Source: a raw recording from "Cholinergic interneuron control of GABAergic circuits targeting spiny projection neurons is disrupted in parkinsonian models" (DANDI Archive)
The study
Cholinergic interneurons release acetylcholine, which acts on GABAergic interneurons that regulate spiny projection neurons. The authors ask how this circuit compares in healthy and parkinsonian mice.

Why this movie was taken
It is one of many repeated trials in which electrically evoked acetylcholine release was imaged in 280 µm sagittal slices from control and model mice. This one is from a male C57BL/6 Parkinson's disease model mouse (keyword: dopamine depletion; exact model not stated), mouse 2 of its group, slice 1, field 4, trial 2. No drug is named in the caption. Two-photon imaging (920 nm) shows GRAB-ACh3.0, a membrane sensor that brightens when it binds extracellular acetylcholine. Left: fluorescence, fixed contrast. Right: dF/F against the 3 s before the pulse, from -20% (black) to +150% (white). The scanned disc is 50 µm across; the corners and central dot are unscanned. The clip has 215 frames over 0 to 10.99 s, about 51 ms apart. A single pulse from a bipolar electrode outside the field is logged at 4.95 s. Frames are smoothed over 3 frames and in space, which blurs onset timing and fine detail; flicker is photon noise. Motion and bleaching are uncorrected, and the view may be rotated or mirrored.

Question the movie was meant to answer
Does the acetylcholine signal change around a single electrical pulse in this field, and if so when, where, by how much and for how long?

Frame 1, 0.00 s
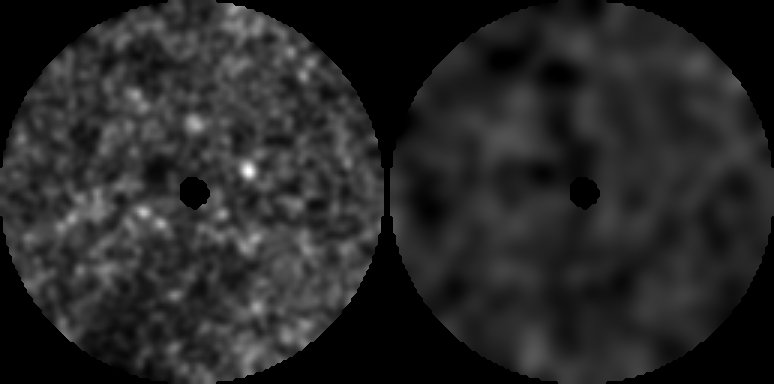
The striatal neuropil here is resting, about five seconds before the pulse. Its acetylcholine comes mainly from cholinergic interneurons, only 1-2% of striatal neurons, whose dense axons reach most of the tissue. From other work, these cells fire spontaneously, even in slices; acetylcholinesterase clears the transmitter quickly, muscarinic autoreceptors restrain further release, and dopamine inhibits the interneurons through D2 receptors. Acetylcholine excites some GABAergic interneurons through nicotinic receptors, and these in turn inhibit spiny projection neurons (PMC9142149). Dopamine depletion could alter this balance, but one field from one model mouse cannot show that without controls.

GRAB-ACh3.0, built on a muscarinic receptor, reports acetylcholine reaching the membranes that carry it, not interneuron spiking itself. Those membranes form a fine, granular mesh; the few bright puncta could be sensor-rich processes or fluorescent granules unrelated to acetylcholine, and the dimmer patches may be somata or fibre bundles with little sensor membrane. Away from the puncta, brightness probably maps sensor abundance. dF/F averages about 6% above the later baseline, and its mottling of several percent is within what photon noise would give, so no local release stands out. The small offset could be sensor not yet bleached by the laser or slightly higher ambient acetylcholine. The pulse will test how much acetylcholine nearby axons can release synchronously and how long it persists.

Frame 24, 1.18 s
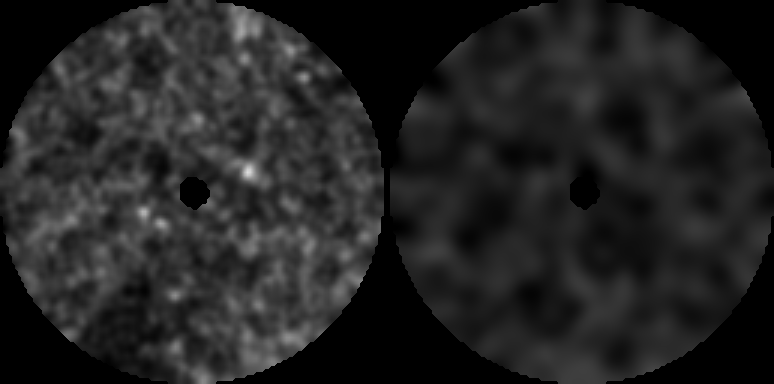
The resting neuropil shows no release event over this first second or so, only a slow decline in sensor fluorescence. Mean dF/F eases from about 6% to 1-3%, gradually and across the field. Bleaching explains this best, because other fields of the study, control and model alike, begin with a similar decline; a slow fall in ambient acetylcholine is not excluded. The faint light and dark patches rearrange within about 0.2 s without recurring at the same place or spreading, as expected of photon noise rather than release from a fixed set of axon varicosities. The brightest punctum and the pair of smaller ones near the field centre hold their positions, as does the dim, sensor-poor patch at the margin, so the tissue is not visibly drifting and these marks are stable structure, not release events.

This quiet does not mean the cholinergic interneurons are silent. If their axons are firing tonically, each spike probably releases little acetylcholine, which acetylcholinesterase removes quickly; such small or asynchronous signals could be lost in the noise or absorbed into the baseline. What can be excluded is a large, synchronous, field-wide release.

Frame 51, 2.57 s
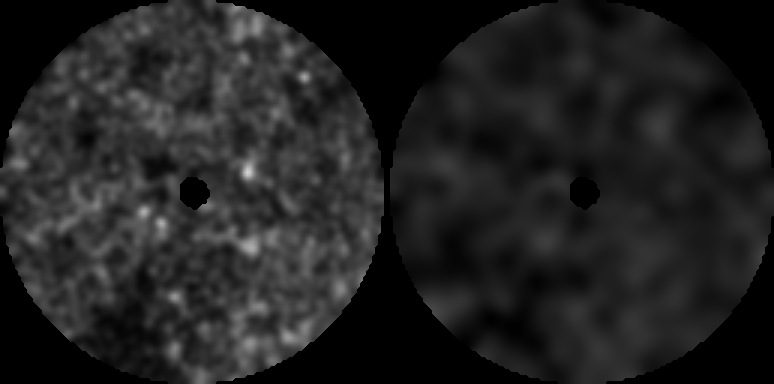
The neuropil's extracellular acetylcholine stays at its resting level, with no release event that stands out. The strongest candidate is a faint dF/F patch at 2.11 s near the edge of the dim, sensor-poor region, but it is gone by 2.36 s and does not spread. Local release from a few axon varicosities could look like this. Photon noise is likelier, because dividing by a low baseline inflates fluctuations where there is little sensor membrane. The bright puncta keep their places, so the same plane remains in view.

The baseline window opens at about 1.95 s, so near-zero dF/F after that is partly built in. The slow decline seen earlier is levelling off, with mean dF/F about 1.5-2% just before that window and under 1% within it. A smooth, flattening fall fits bleaching of the sensor, or background fluorescence, better than a sequence of release events. Any tonic interneuron firing is therefore either balanced by acetylcholinesterase or too weak to detect; this trace cannot say which.

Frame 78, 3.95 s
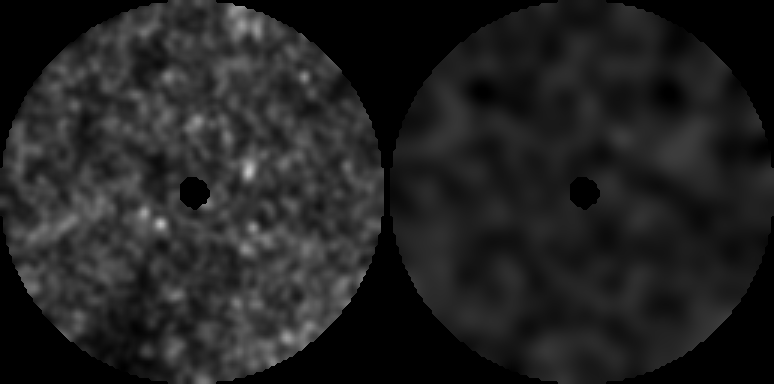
The neuropil remains at rest one second before the pulse, with no sustained or field-wide change in extracellular acetylcholine. Faint dF/F patches appear at the edge of the sensor-poor region at 2.77 s, below the field centre at 3.29 s and beside the unscanned dot at 3.70 s. Each fades by the next sampled moment without spreading, so none is distinguishable from photon noise. The bright puncta hold position, so the same sensor-bearing membranes are still being sampled.

Slicing probably contributes to this quiet. In intact animals, thalamic and cortical inputs help cholinergic interneurons pause and fire together, whereas a slice cuts much of that drive. Interneurons firing out of step would release acetylcholine at scattered sites and times, leaving no common rise for the sensor to report. The pulse should impose that missing synchrony by exciting many axons at once, and this flat baseline makes a shared rise easy to recognise.

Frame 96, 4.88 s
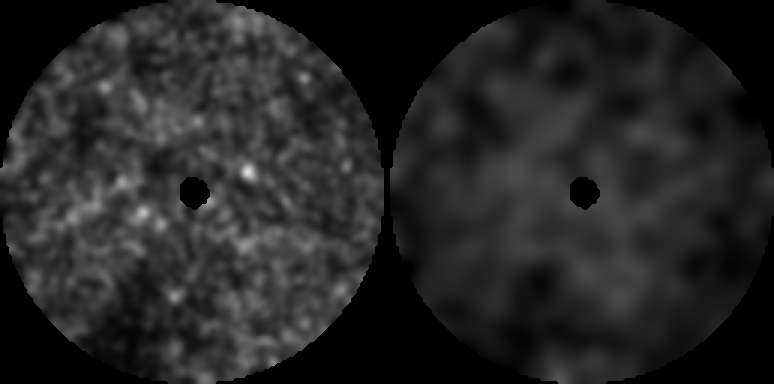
The neuropil stays at rest until 4.72 s, then shows what is probably the first trace of evoked acetylcholine at 4.88 s. dF/F rises weakly, by roughly 10-20%, across much of the central field, while parts of the margin stay near zero. Earlier flicker was small and patchy, including a spot below the centre at 4.72 s. This rise is broader, as expected if many axons release together, but one weak frame cannot yet rule out noise.

It appears about 70 ms before the logged pulse, yet this need not mean spontaneous release. The three-frame smoothing mixes in the next frame, whose scan may span the pulse. If so, the central bias could reflect when each part of the field was scanned rather than where release began. A chance synchronous burst of interneuron firing is less likely. Persistence and growth in the next frames would favour evoked release; the puncta remain in place, arguing against tissue movement.

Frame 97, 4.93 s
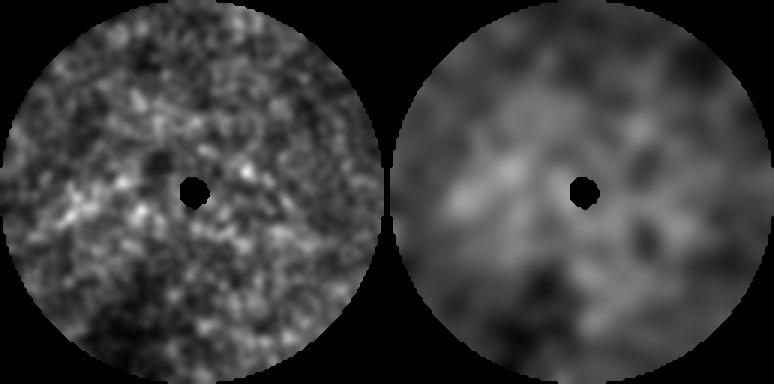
The neuropil is now releasing acetylcholine synchronously. The weak rise of the previous frame has grown within about 50 ms to roughly 40-60% dF/F across the central field, with patches near 80-90%. This growth supports evoked release over noise or a chance burst. The apparent lead of about 20 ms on the logged pulse fits the three-frame smoothing.

The pulse has probably fired many cholinergic axons directly, opening their calcium channels and releasing vesicles from many varicosities within milliseconds. Acetylcholine is apparently outrunning acetylcholinesterase for now. Glutamatergic fibres driving the interneurons could contribute, but the blurred onset cannot separate the two routes.

The rise is uneven: the strongest patches overlie sensor-rich mesh to one side of the centre, the margin lags, and the sensor-poor region stays near or below baseline. That region may be a soma or fibre bundle with little sensor membrane, so its silence does not show absent acetylcholine. Scan order could still explain the central bias.

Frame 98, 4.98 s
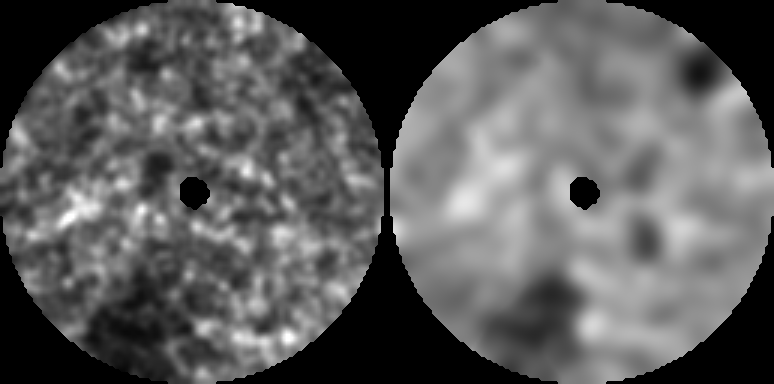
Acetylcholine has now risen across nearly the whole neuropil. dF/F has climbed within about 50 ms to roughly 65-80% on average, with patches near 120-130%, so release still exceeds clearance by acetylcholinesterase as the sensor reports it. Sensor activation and three-frame smoothing both stretch this rise, which is probably faster in the tissue.

The margin has largely caught up, making the earlier central lead a product of scan order rather than of release starting centrally: other fields of the study, control and model, rise centre-first in just the same way. Diffusion from a central source could hardly fill the disc this evenly so soon, whereas many varicosities releasing together would.

The strongest patches keep their places and brighten, probably reflecting nearby release sites or more responsive sensor membrane. Three compact gaps, about 3-5 µm wide, respond far less. They are not dim tissue: each coincides with a bright resting punctum, including the brightest one beside the centre. Their light is therefore mostly fluorescence that does not follow acetylcholine, probably autofluorescent granules, such as those in microglial lysosomes (PMC8973892), or sensor trapped inside a cell. A larger, soma-sized part of the sensor-poor region also responds weakly, with almost no change at its core. Acetylcholine could still be present around all of these.

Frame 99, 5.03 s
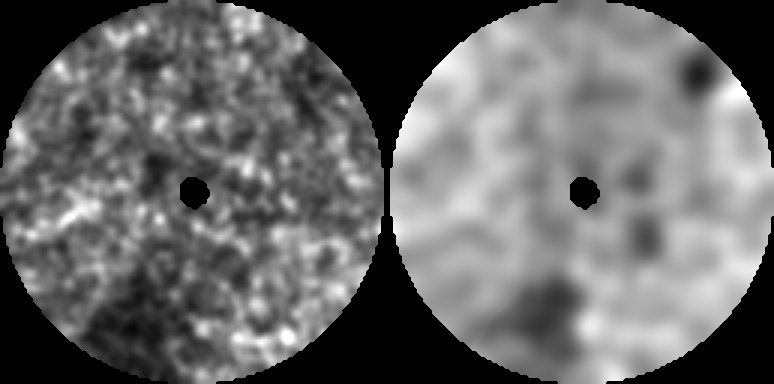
Acetylcholine is nearing its peak in this neuropil. Sensor occupancy is still rising overall, to a field mean of about 86%, but the centre has stopped growing at roughly 75%, while the margin has climbed to about 90% on average, with spots near 130-150%. One pulse gives a brief burst of vesicle fusion, so release itself has probably ended; the sensor's own kinetics and the frame smoothing would carry the signal on upward.

The strong patch to one side of the centre no longer stands out, because its surroundings have risen to meet it rather than because it has collapsed. Scan timing explains much of this reversal between centre and margin better than acetylcholine spreading outward, though a stronger response along parts of the margin is possible.

The compact gaps persist. Since dF/F already divides by baseline brightness, and these spots are bright at rest, their light probably comes largely from non-responding background or intracellular sensor. Dim spots elsewhere, with little sensor membrane, respond almost as strongly as their neighbours, so a shortage of sensor alone does not make a gap. Display damping of dim areas exaggerates the weak response of the outer sensor-poor region, but not that of its core.

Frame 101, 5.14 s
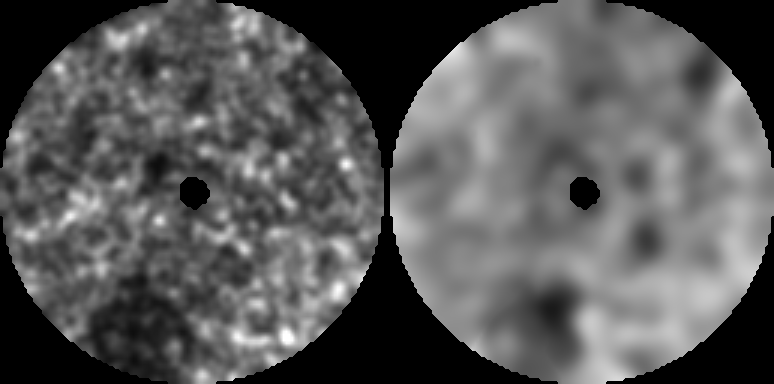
The neuropil has passed its acetylcholine peak and is now clearing the transmitter. Overall dF/F is highest near 5.03 s, about 80 ms after the logged pulse, at a field mean of about 86%, then declines through 5.08 s; by 5.14 s much of the centre is at roughly 40-80% and the margin at 45-100%, averaging about 58% and 72%. Because the drop is shared across the disc while the bright puncta hold position, it reflects falling sensor activation better than local movement, and the slow pre-pulse decline was nowhere near this fast.

With release probably over, acetylcholinesterase hydrolysis and diffusion would now dominate. In other striatal slices, inhibiting acetylcholinesterase lengthens the single-pulse GRAB-ACh3.0 decay (PMC13449880), so clearance helps set its pace. Unbinding from the sensor probably adds to it, so free acetylcholine should have fallen somewhat faster than this signal.

The margin trails the centre in the fall as it did in the rise. Scan timing explains part of that, but a delay within one scan accounts for only about half of the gap, so a larger or slower local signal at the margin probably adds to it. The two compact gaps beside the centre persist, while the one near the margin contrasts less, perhaps through noise.

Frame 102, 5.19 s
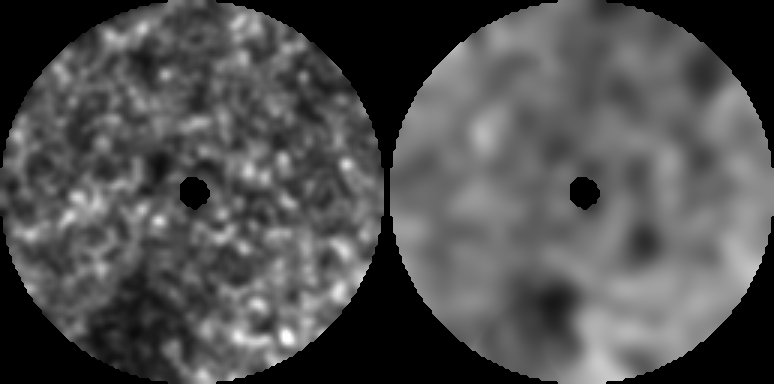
The neuropil is still clearing acetylcholine, with no second wave of release. Within about 50 ms, dF/F falls to roughly 50% around the centre and 60% along the margin. The margin loses at least as much as the centre, which narrows the gap between them; scan timing accounts for much of what remains, with a somewhat larger response along parts of the margin making up the rest.

One patch, a few micrometres across and to one side of the centre, resists the decline, staying near 90-100% while its surroundings dim. Continued release from a few varicosities or locally slower clearance could do this, but adjacent smoothed frames share data, so photon noise may be carried over.

The gap below and beside the centre persists, as does the least responsive part of the sensor-poor region, whereas the upper gap is blending into its surroundings. That upper gap lies over the brightest resting punctum, so its steady fluorescence dilutes the response without necessarily abolishing it, and its contrast should shrink as the whole field dims.

Nicotinic receptors on GABAergic interneurons probably felt a briefer pulse of acetylcholine than this sensor decay implies.

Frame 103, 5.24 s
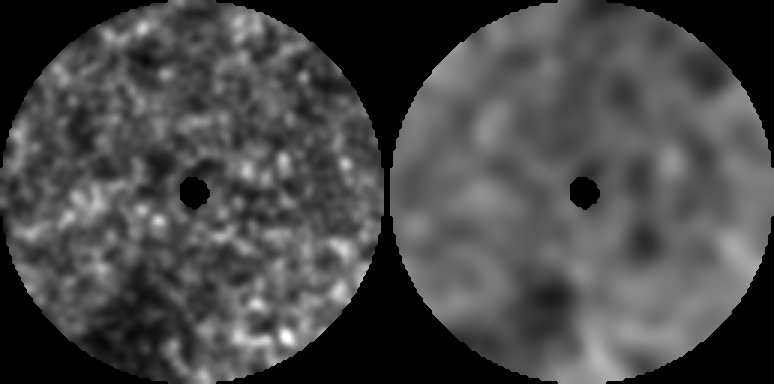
The neuropil is still clearing acetylcholine, now slightly more slowly than just after the peak. dF/F slips to about 42% around the centre and 50% along the margin, just over half its peak some 0.2 s after it. Slowing is expected of a roughly exponential decay, whether its pace is set by hydrolysis and diffusion of remaining acetylcholine, by unbinding from the sensor, or by both. None of these requires transmitter still to be released.

The patch that resisted the decline has now dimmed to roughly 70-75%, which weakens the case for continued release there. The gap below and beside the centre remains weakly responsive, as does the core of the sensor-poor region. The upper gap stands out again, as noise varies its contrast against the neighbouring mesh.

In other work, synchronous interneuron activation recruits GABAergic interneurons that briefly inhibit the cholinergic cells themselves, and one study found that dopamine depletion abolished GABAergic inhibition, including a pause, in the cholinergic interneurons that also release GABA (PMC5897732). If inhibition does occur here, tonic release could pause, and a later dip below baseline might reveal it; none is visible yet.

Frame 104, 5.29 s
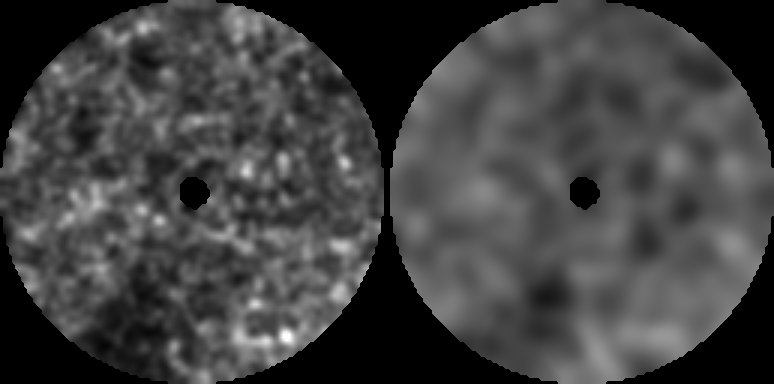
The neuropil is still losing sensor-bound acetylcholine, with dF/F down to about 35% around the centre and 40% along the margin. The fall remains field-wide and gradual, as expected for one evoked burst followed by hydrolysis and sensor unbinding, with no sign of renewed release.

The two gaps beside the centre persist, as does the unresponsive core of the sensor-poor region, supporting a structural cause. A further compact gap now stands out nearby, where the response was only slightly low before; photon noise is likelier than sudden local clearance. A few spots stay near 60-70%, but they are fading or merely holding while their neighbours dim, so they do not indicate ongoing release.

In healthy striatum, the same pulse would also release dopamine, which can pause cholinergic interneurons through D2 receptors. Dopamine depletion should weaken that brake, but any effect on this decay needs control slices to reveal.

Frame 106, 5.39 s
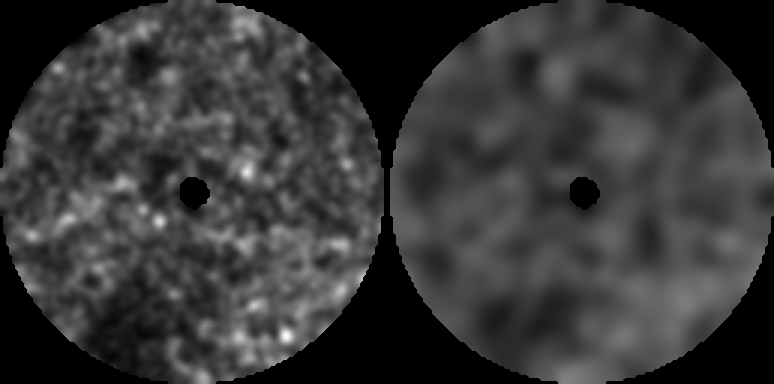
The neuropil has lost most of its evoked acetylcholine signal about 0.35 s after the peak, with a field mean near 26%, less than a third of its maximum. The decline continues steadily through 5.34 s: half of the peak was gone about 0.23 s after it, and from there the fall is close to exponential with a time constant near 0.26 s. That pace does not belong to the sensor alone. Other fields of the study, read by the same sensor, decay with constants from about 0.2 to 0.5 s, so clearance or lingering transmitter probably shapes the tail as well as GRAB-ACh3.0 unbinding.

The spots that had stayed near 60-70% have largely sunk into their surroundings, which favours noise over sustained release. The further compact gap has faded too, as expected of noise, and the upper one is no longer distinct; only the gap below and beside the centre clearly persists.

A sensor-rich sector of the margin next to the sensor-poor region retains more signal, averaging near 40% while most other sectors are at 20-30%. Its outer part also halves more slowly, in about 0.3 s rather than the 0.2 s of most of the margin, so slower clearance or longer release there is possible; this needs averaging over trials. No dip below baseline yet suggests a pause in tonic release.

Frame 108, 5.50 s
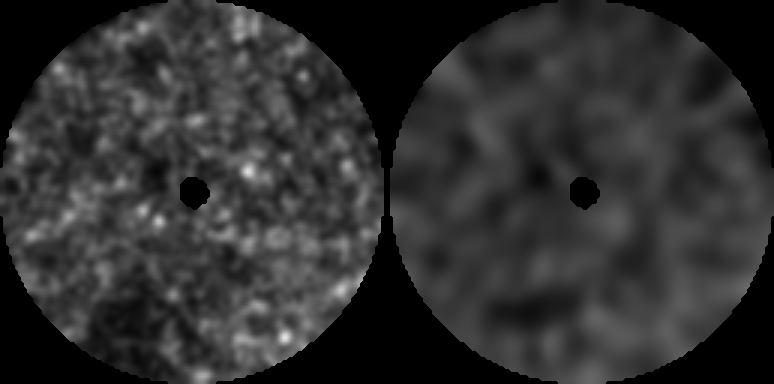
The neuropil is approaching its resting acetylcholine signal about half a second after the pulse. dF/F slips through 5.44 s to a field mean of about 16%, so the steps are now small, as expected when a dwindling pool of bound sensor releases its ligand. Vesicle release is probably long over, and any residual transmitter is hard to tell from this tail.

The marginal sector next to the sensor-poor region has fallen to about 25%, against about 15% over most of the field. It started only modestly higher but keeps a larger share of its peak, so a larger initial response is not the whole story. Acetylcholine may clear more slowly there, for instance where acetylcholinesterase is sparser; one trial cannot establish that. The gap below and beside the centre is now shallower and less compact, as expected for a weakly responding structure once its surroundings dim.

The sensor-poor core and a small dim spot beside the centre touch or dip slightly below baseline. Noise is larger where baseline fluorescence is low, so it is likelier than a pause in tonic release, which should lower the signal field-wide.

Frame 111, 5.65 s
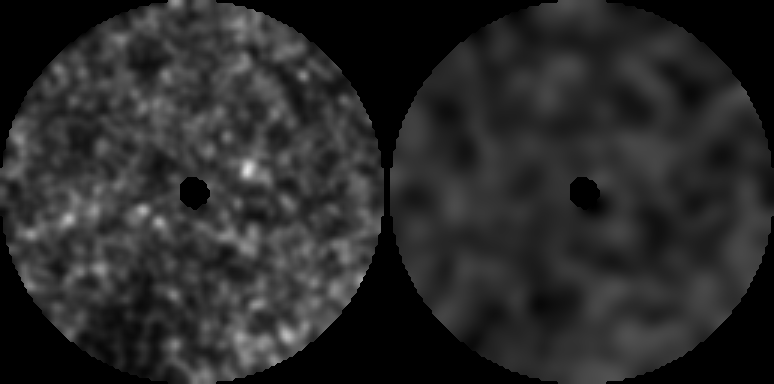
The neuropil has nearly returned to its resting acetylcholine level about 0.6 s after the peak. dF/F now averages about 9% across the disc, down from about 16% at 5.50 s, so the remaining signal is close in size to the photon noise of any one spot. The mottling rearranges within 50-100 ms, as it did before the pulse, so most local contrast no longer maps differences in release.

The marginal sector that held more signal is now only a few percent above the rest, as expected when a slightly slower local tail is also running out. A small spot at the edge of the unscanned dot falls below baseline at 5.60 s and stays there at 5.65 s, but these smoothed frames share data, and a similar spot farther out largely fades. These spots are probably noise or scan-edge error. With no field-wide undershoot, the sensor shows no pause in tonic release, though a slow residual tail could mask a small one.

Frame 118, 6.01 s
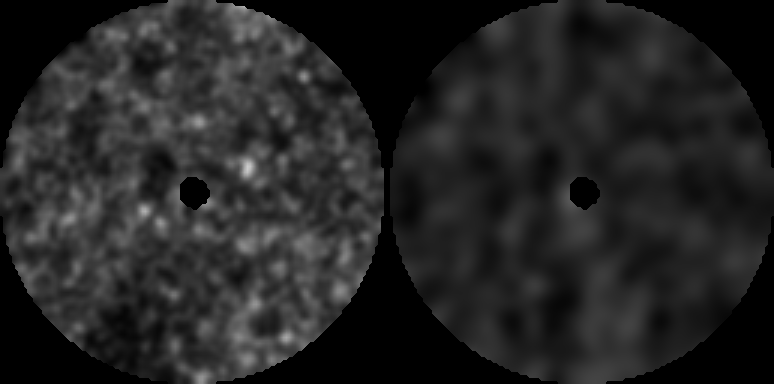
The neuropil is back at, or within noise of, its resting acetylcholine level about one second after the pulse. Mean dF/F eases from about 9% to 3%, with only a slow field-wide decline over the last few frames. The evoked signal has thus largely disappeared within about 0.8-1 s, its tail reflecting some mixture of sensor unbinding and the last clearance of transmitter.

The dip at the edge of the unscanned dot has vanished, and part of that edge is now slightly above baseline, which supports noise or scan-edge error. A dark patch beside the sensor-poor region recurs around the same place through most of the interval. Low baseline fluorescence or a slight focus shift explains it better than a local fall in acetylcholine.

The field as a whole still does not undershoot. If the interneurons paused, the lost tonic acetylcholine was too small for this sensor to reveal, or ambient levels were already low.

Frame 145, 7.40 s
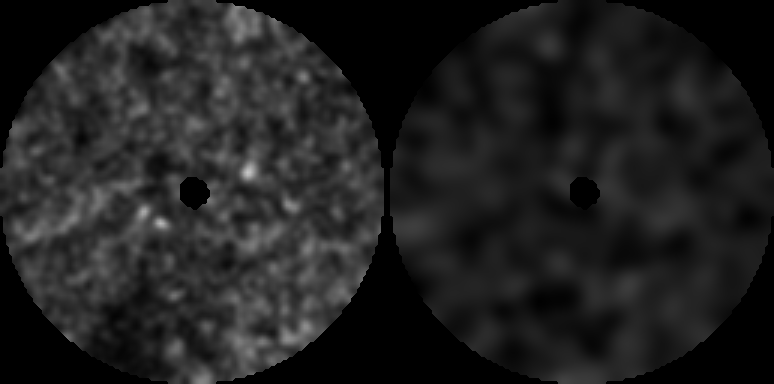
The neuropil has settled at its resting acetylcholine level, and no second release follows. The slight excess left at 6.01 s is gone by about 6.2-6.3 s, so it was probably the end of the evoked tail. dF/F then stays near zero, easing to about 2% below it by 6.93-7.40 s.

This faint deficit is not a clear undershoot, because the field already sat 1-2% below zero just before the pulse. The signal has therefore come back close to its immediate pre-pulse level. The slow downward drift that began at the start of the recording is enough to explain it, and the same drift appears in other fields, control and model, which points to bleaching. A small reduction in tonic release, through an interneuron pause or muscarinic autoreceptor feedback, could hide within a shift of this size but is not needed.

Darker spots appear below the unscanned dot at 6.47 s and beside it at 6.93 s, then shift or fade, as noise would. The bright puncta stay in place, arguing against large sideways drift.

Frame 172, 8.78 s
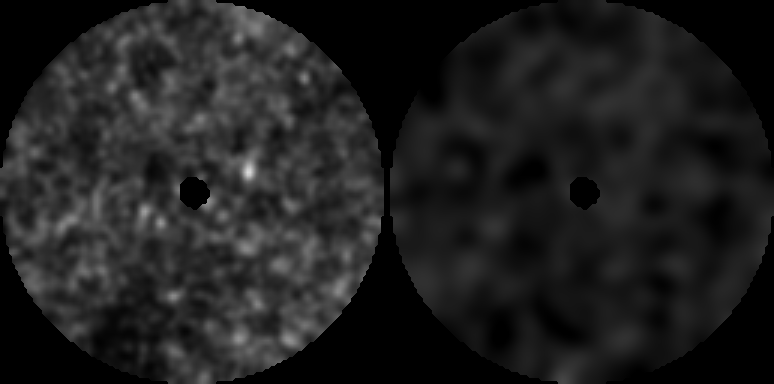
The neuropil stays at its resting acetylcholine level nearly four seconds after the pulse, with no second release. dF/F remains about 2% below zero, close to where it stood just before the pulse, and neither recovers nor clearly deepens within this interval. A pause in cholinergic interneuron firing usually lasts a few hundred milliseconds in other work, so a shift this long, continuing a decline that preceded the pulse, fits slight bleaching better, although a lasting fall in tonic release cannot be excluded.

Local dips still come and go. One beside the unscanned dot is present at 8.32 s and, in altered shape, at 8.52 s, then disappears by 8.78 s, when another lies on the opposite side over a sensor-poor gap. Noise or scan-edge error explains these better than local acetylcholine loss. The brightest punctum stays in place; the smaller pair looks a little weaker at 8.78 s, by no more than noise would give.

